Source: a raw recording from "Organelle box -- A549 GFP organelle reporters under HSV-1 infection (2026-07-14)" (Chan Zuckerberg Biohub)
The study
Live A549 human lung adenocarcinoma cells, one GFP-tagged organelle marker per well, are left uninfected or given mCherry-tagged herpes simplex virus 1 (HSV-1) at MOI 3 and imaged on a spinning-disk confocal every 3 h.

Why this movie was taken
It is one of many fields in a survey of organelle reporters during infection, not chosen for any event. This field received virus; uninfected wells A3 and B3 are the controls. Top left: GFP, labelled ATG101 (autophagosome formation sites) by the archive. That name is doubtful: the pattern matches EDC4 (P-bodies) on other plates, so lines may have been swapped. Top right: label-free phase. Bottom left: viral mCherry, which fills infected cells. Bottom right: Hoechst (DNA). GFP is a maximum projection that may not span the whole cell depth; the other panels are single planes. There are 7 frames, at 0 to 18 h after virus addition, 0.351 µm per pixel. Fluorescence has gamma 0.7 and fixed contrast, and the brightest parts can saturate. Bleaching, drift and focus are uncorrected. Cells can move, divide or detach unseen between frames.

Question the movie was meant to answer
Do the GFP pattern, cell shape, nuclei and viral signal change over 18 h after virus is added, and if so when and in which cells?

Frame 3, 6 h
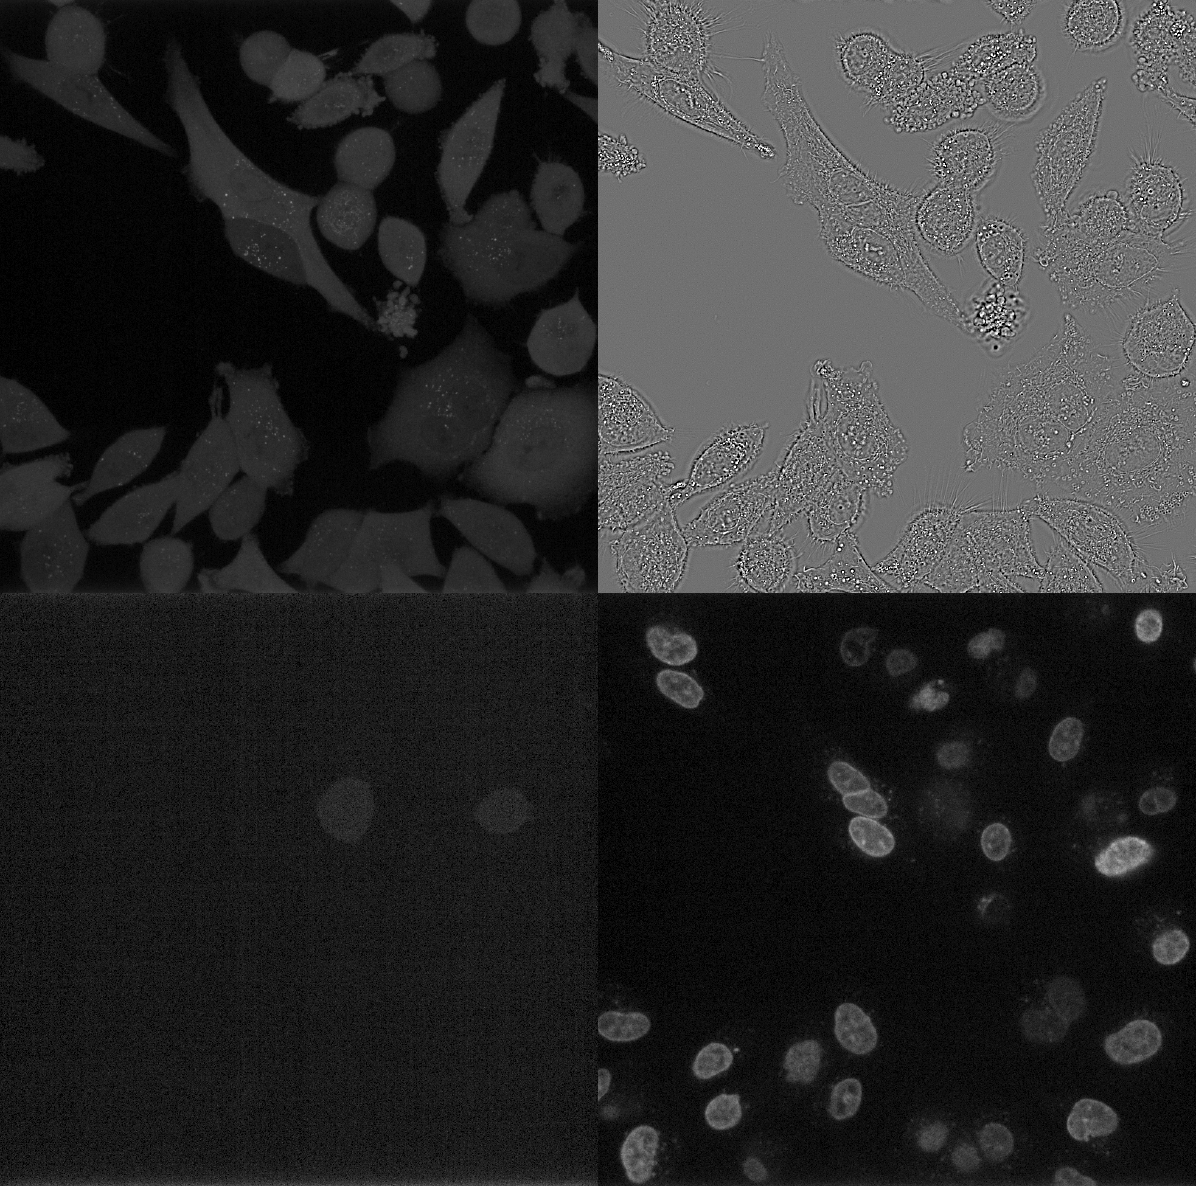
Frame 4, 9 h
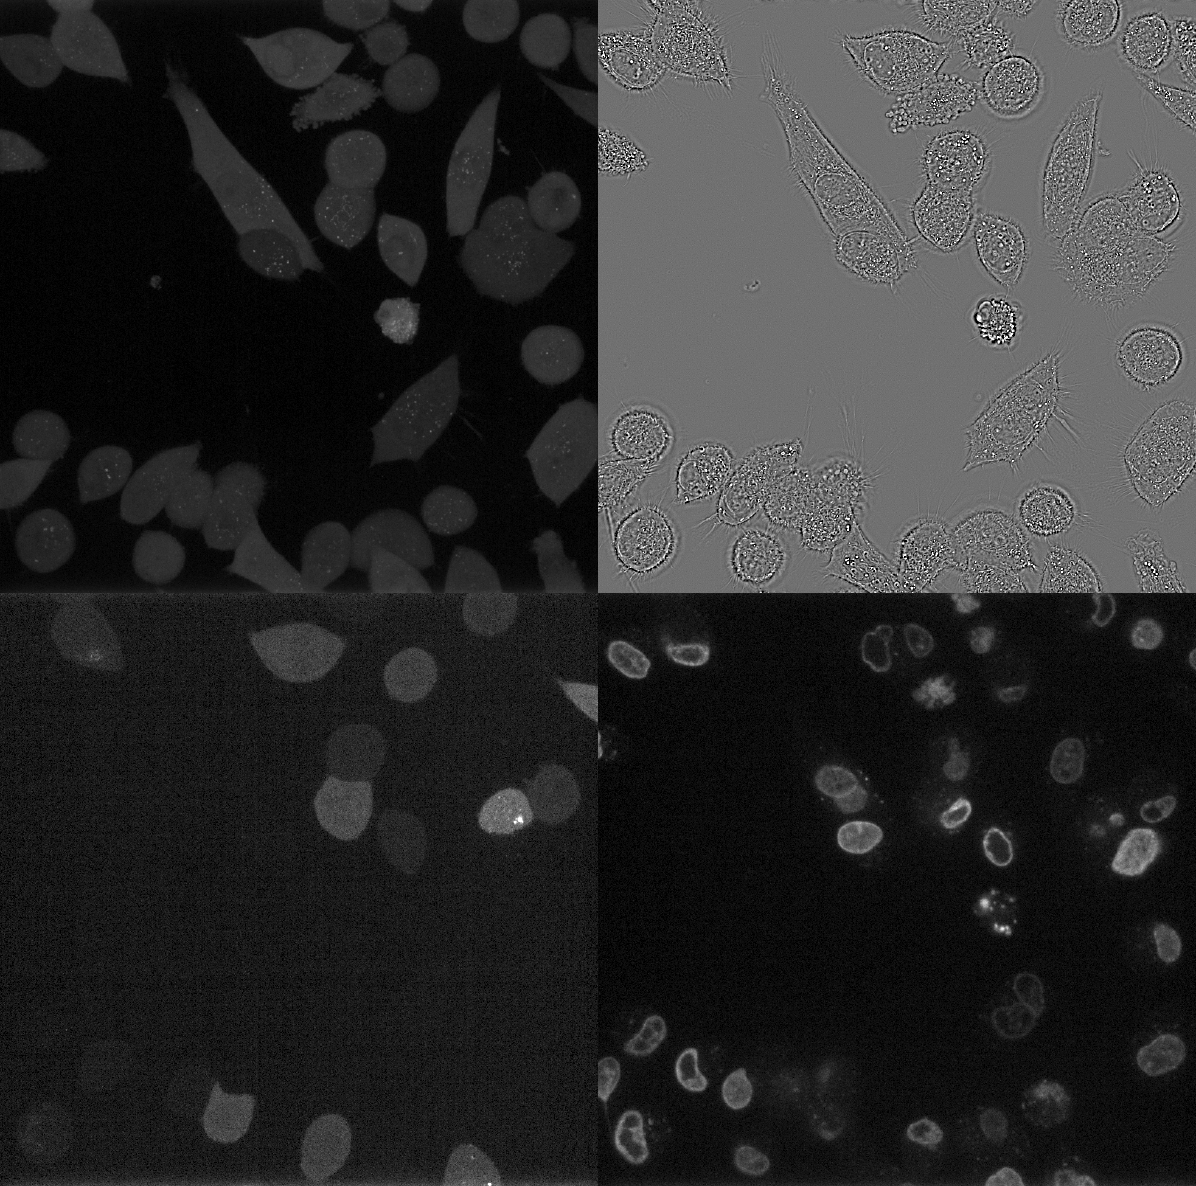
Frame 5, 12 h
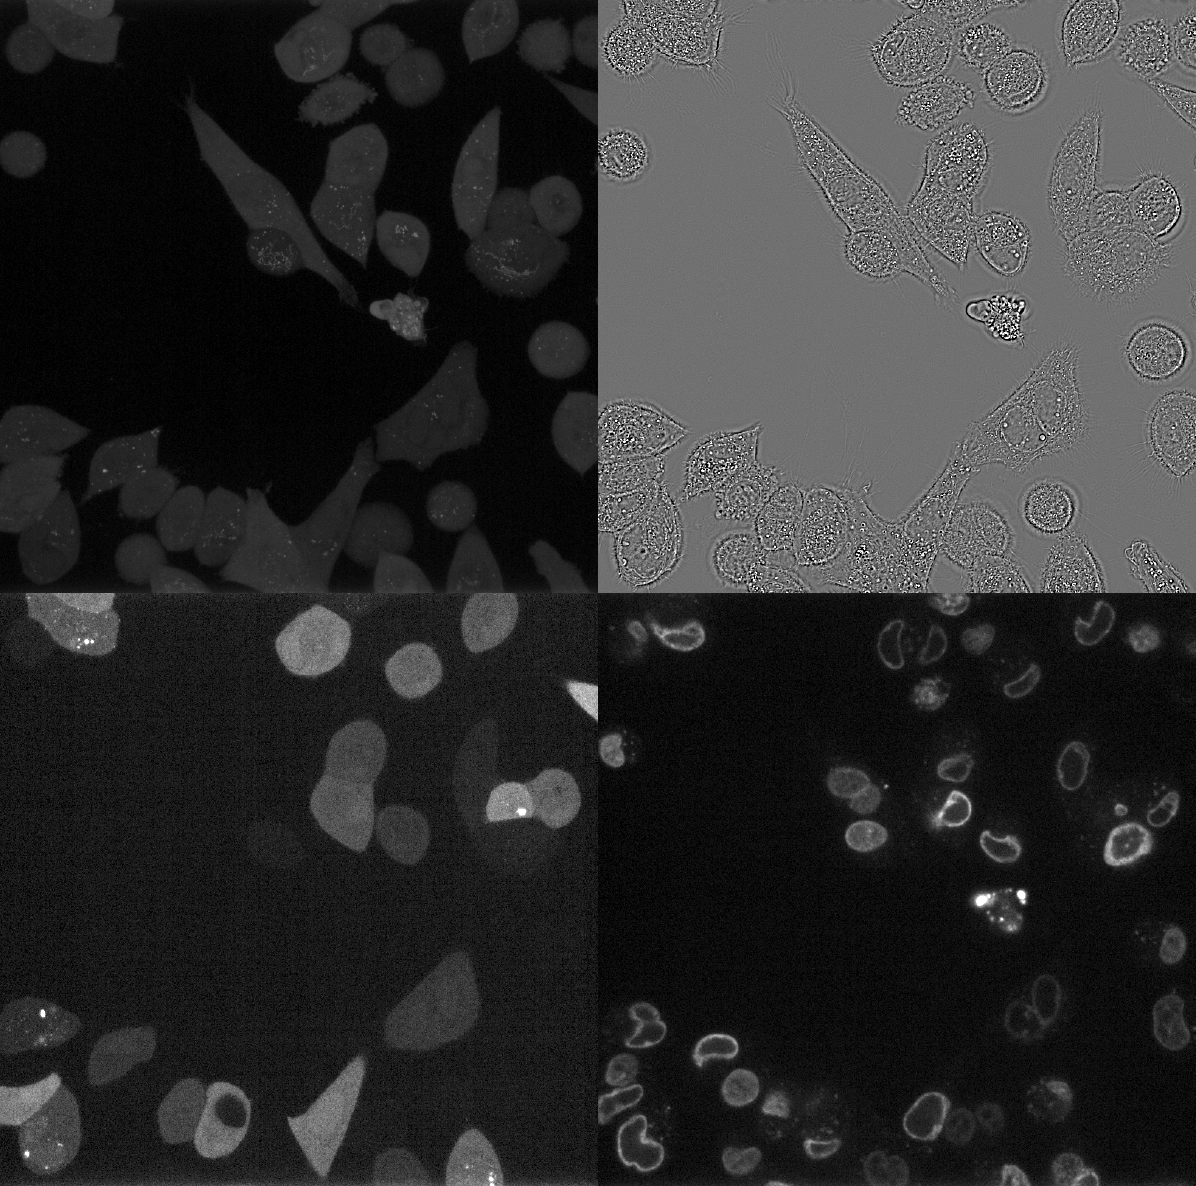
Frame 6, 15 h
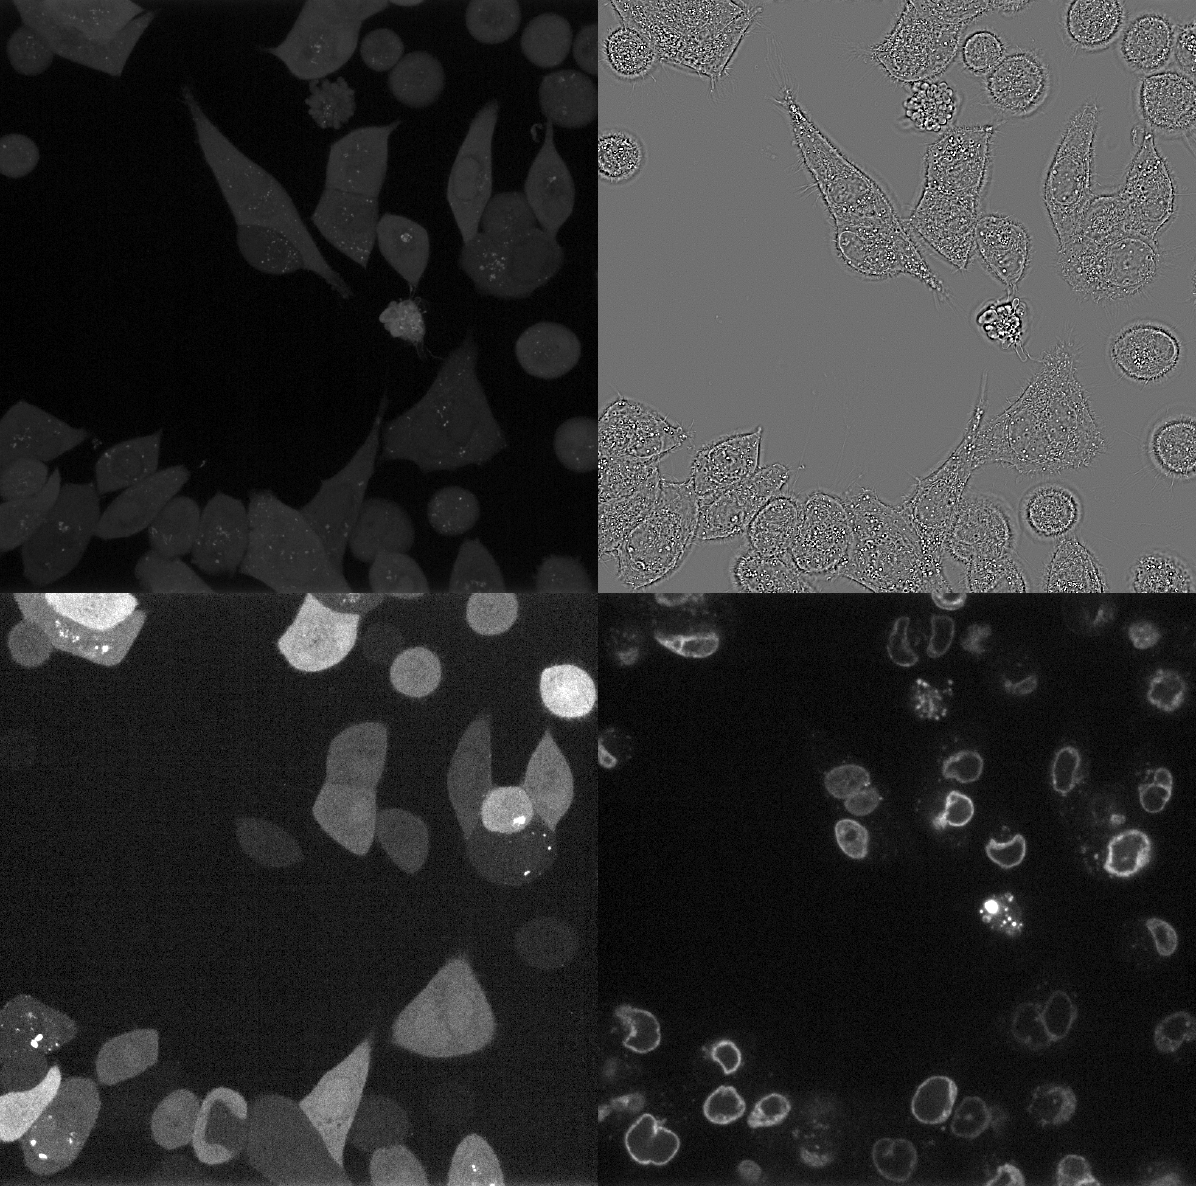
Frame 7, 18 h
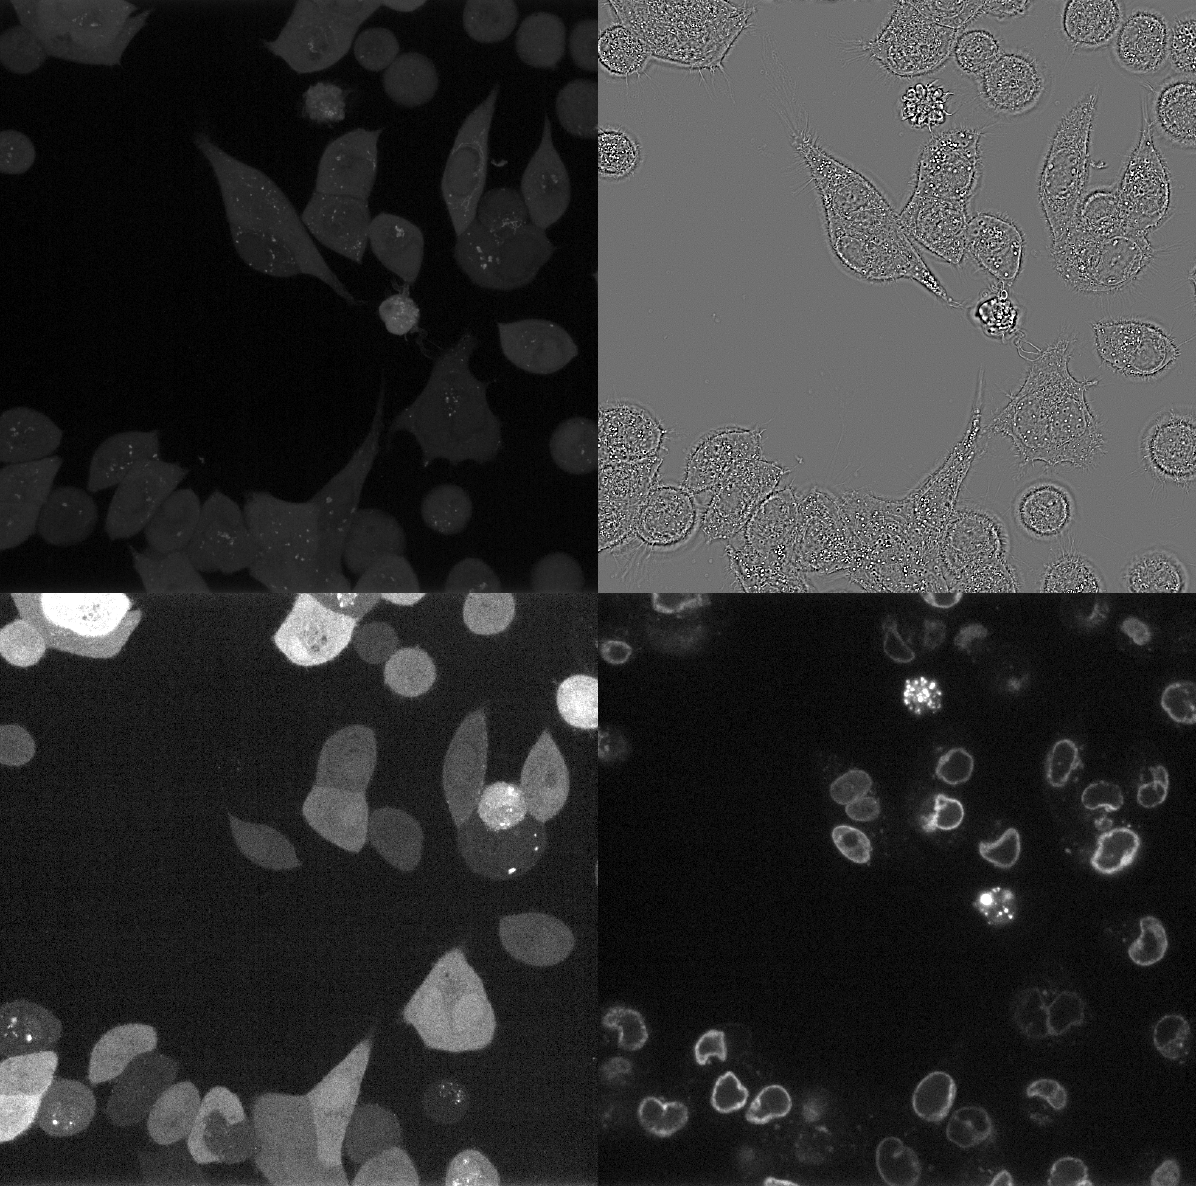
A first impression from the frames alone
The GFP marker changes from round puncta to winding threads, then back to puncta or clumps. Seen: three cells form threads or a mesh joining puncta at 12 h. Two of them have lost the threads by 15 h, and two other cells show them at 18 h. The notes report similar threads in other virus-treated fields but not in the uninfected fields examined. The three 12 h cells differ in infection stage: one was mCherry-positive by 9 h and two had just turned on. The spindle cell turned on at 12 h but showed threads only at 18 h. No fixed delay from mCherry onset therefore fits. A transient transport or membrane state is possible. Neither P-bodies nor autophagosome initiation sites would normally be expected to look like this. Inference: particles strung along microtubules, tubulated membrane, or fast motion smeared by the projection.

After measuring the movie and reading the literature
Dots briefly become threads in HSV-1-exposed cells
In 14 cells across three fields from wells given herpes simplex virus (about 104 nuclei at 12 h), a green marker that normally forms round dots formed winding threads or nets, which I did not see in three uninfected fields (about 114 nuclei); the cause is untested.

Three tests that would settle this could not be run: separate z-slices, uninfected cells matched for rounding, and stains for the thread scaffold. What follows is a confirmed appearance with an untested cause.

The green marker normally forms round dots. All five cells named by the first reader show threads at the stated times, and two more in the same field do too. Adding the other virus-exposed fields gives 14 tracked cells in three fields from two wells, against about 104 nuclei segmented at 12 h. None was seen in three uninfected fields with about 114 nuclei. With labels hidden, 16 of 157 virus-exposed windows and 0 of 227 uninfected windows were definite threads, though I had seen most infected fields beforehand.

The threads are short-lived: of 10 cells with a later frame, 8 had lost them by the next one. The teardrop-derived cell kept short threads, and four cells end on a thread frame, so a full return is not general.

Bright signal rose about 2-fold or more in 12 of 14 cells but not in two. This suggests added marker, but I chose these cells for their bright threads, and uninfected cells also double in 13-31% of steps. Automated measures are weaker than the eye. The random-placement test passes 63 of 84 virus-exposed but also 34 of 84 uninfected windows. Continuity along the object is higher in threads, with overlap. Only the three longest meshes stand clear of the uninfected windows in that test.

Projection could have produced or exaggerated the pattern: a dot moving during the z-stack would draw a line and be counted repeatedly. Branching nets, nuclear-contour arcs and sharp dots in neighbours argue against this but do not exclude it. Shape is also confounded, because infected-well cells retract and controls stay flat.

On timing, threads appear within 3 h of the first mCherry frame in 9 of 14 cells, later in three (one of uncertain ownership), and in two without detectable mCherry, one of which stays negative for nine more hours. The reader is right that no fixed delay fits, but there is clustering near onset. Visible reporter is not required.

The record has no paper. The nearest opened result is ICP0, whose short-lived perinuclear lines disperse to globules (PMC2882321). Branched mitochondria in infection are another possible scaffold (PMC9262197). What may be new is a host ATG101- or EDC4-labelled structure behaving this way; my ten searches found no such report. Transient recruitment to an unidentified scaffold is my leading reading, at about 0.45.

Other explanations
1. Motion smear in the maximum projection, about 0.2. For: a moving dot is counted in several slices, raising both length and bright excess; thread peaks are often dimmer than dot peaks. Against: branched meshes, arcs along the nucleus, and sharp dots in neighbours in the same frames. Not excluded without slices.
2. Existing dots lining up along microtubules, about 0.15. For: many threads look beaded; E and D3_0 c show little change in bright excess. Against: 12 of 14 cells gain about 2-fold or more, though that is partly circular.
3. Cell retraction, rounding or re-spreading rather than infection, about 0.15. For: most cells in virus wells retract from 6 h while controls stay flat, so shape is confounded; two thread cells are mCherry-negative. Against: many round neighbours lack threads, large flat cell C has them, and the few round control cells show dots.
4. Clustered dots merging, about 0.05 overall. For: the random-placement null also fails in 34 of 84 uninfected windows, and weaker cases such as E at 12 h could be this. Against: the three longest meshes, and greater continuity in threads.
5. Bleed-through, under 0.02: mCherry and Hoechst show no matching threads.

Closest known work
Nearest: PMC2882321 (opened, passages read). In HSV-1-infected Vero cells ICP0 forms transient linear cytoplasmic arrays encircling the nucleus that disperse into globular bodies within 10-20 min; lines of a RING mutant coincide with bundled microtubules. Same: short-lived perinuclear lines becoming globules. Differs: viral ICP0 and tubulin in Vero cells. Left as new: a GFP-tagged host marker (ATG101 or EDC4) doing something similar in A549 cells, including two without detectable mCherry.
PMC9262197 (opened, passages read): mitochondria become elongated, branched networks in HSV-1 infection. Differs: mitochondria, and progressive rather than brief.
PMC4974515 (opened, passages read): 2016 review; lists cytomegalovirus raising P-body proteins including EDC4; no HSV-1 P-body entry in the passages read.
PMC12294389 (search abstract only, not opened): GFP-LC3 shows no nuclear staining in HSV-1 infection; threads not mentioned.
PMC6739445 (search abstract only, not opened): ATG13 and FIP200 in mitophagy on an ER platform; not HSV-1.

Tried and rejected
Whole-frame counts of long objects did not separate the groups: edges, debris and dense dots also give long objects. The random-placement null looked decisive on chosen cells but was not specific when run on all interior windows, so it is no longer used as proof. A first run of the fluctuation test returned nothing and was rerun; its automatic tracking missed the known thread cells. Scoring was only partly blind: I had already seen most infected fields, and black backgrounds hint at condition. Cell C3_13 d has threads at 15 h but an uncertain earlier identity, so it is a 15th cell left out of the 14. Nuclear counts are rough Hoechst segmentations at 12 h. Repeat meshes at C3_13 9 h were scored only probable in hidden scoring but are obvious at full size.

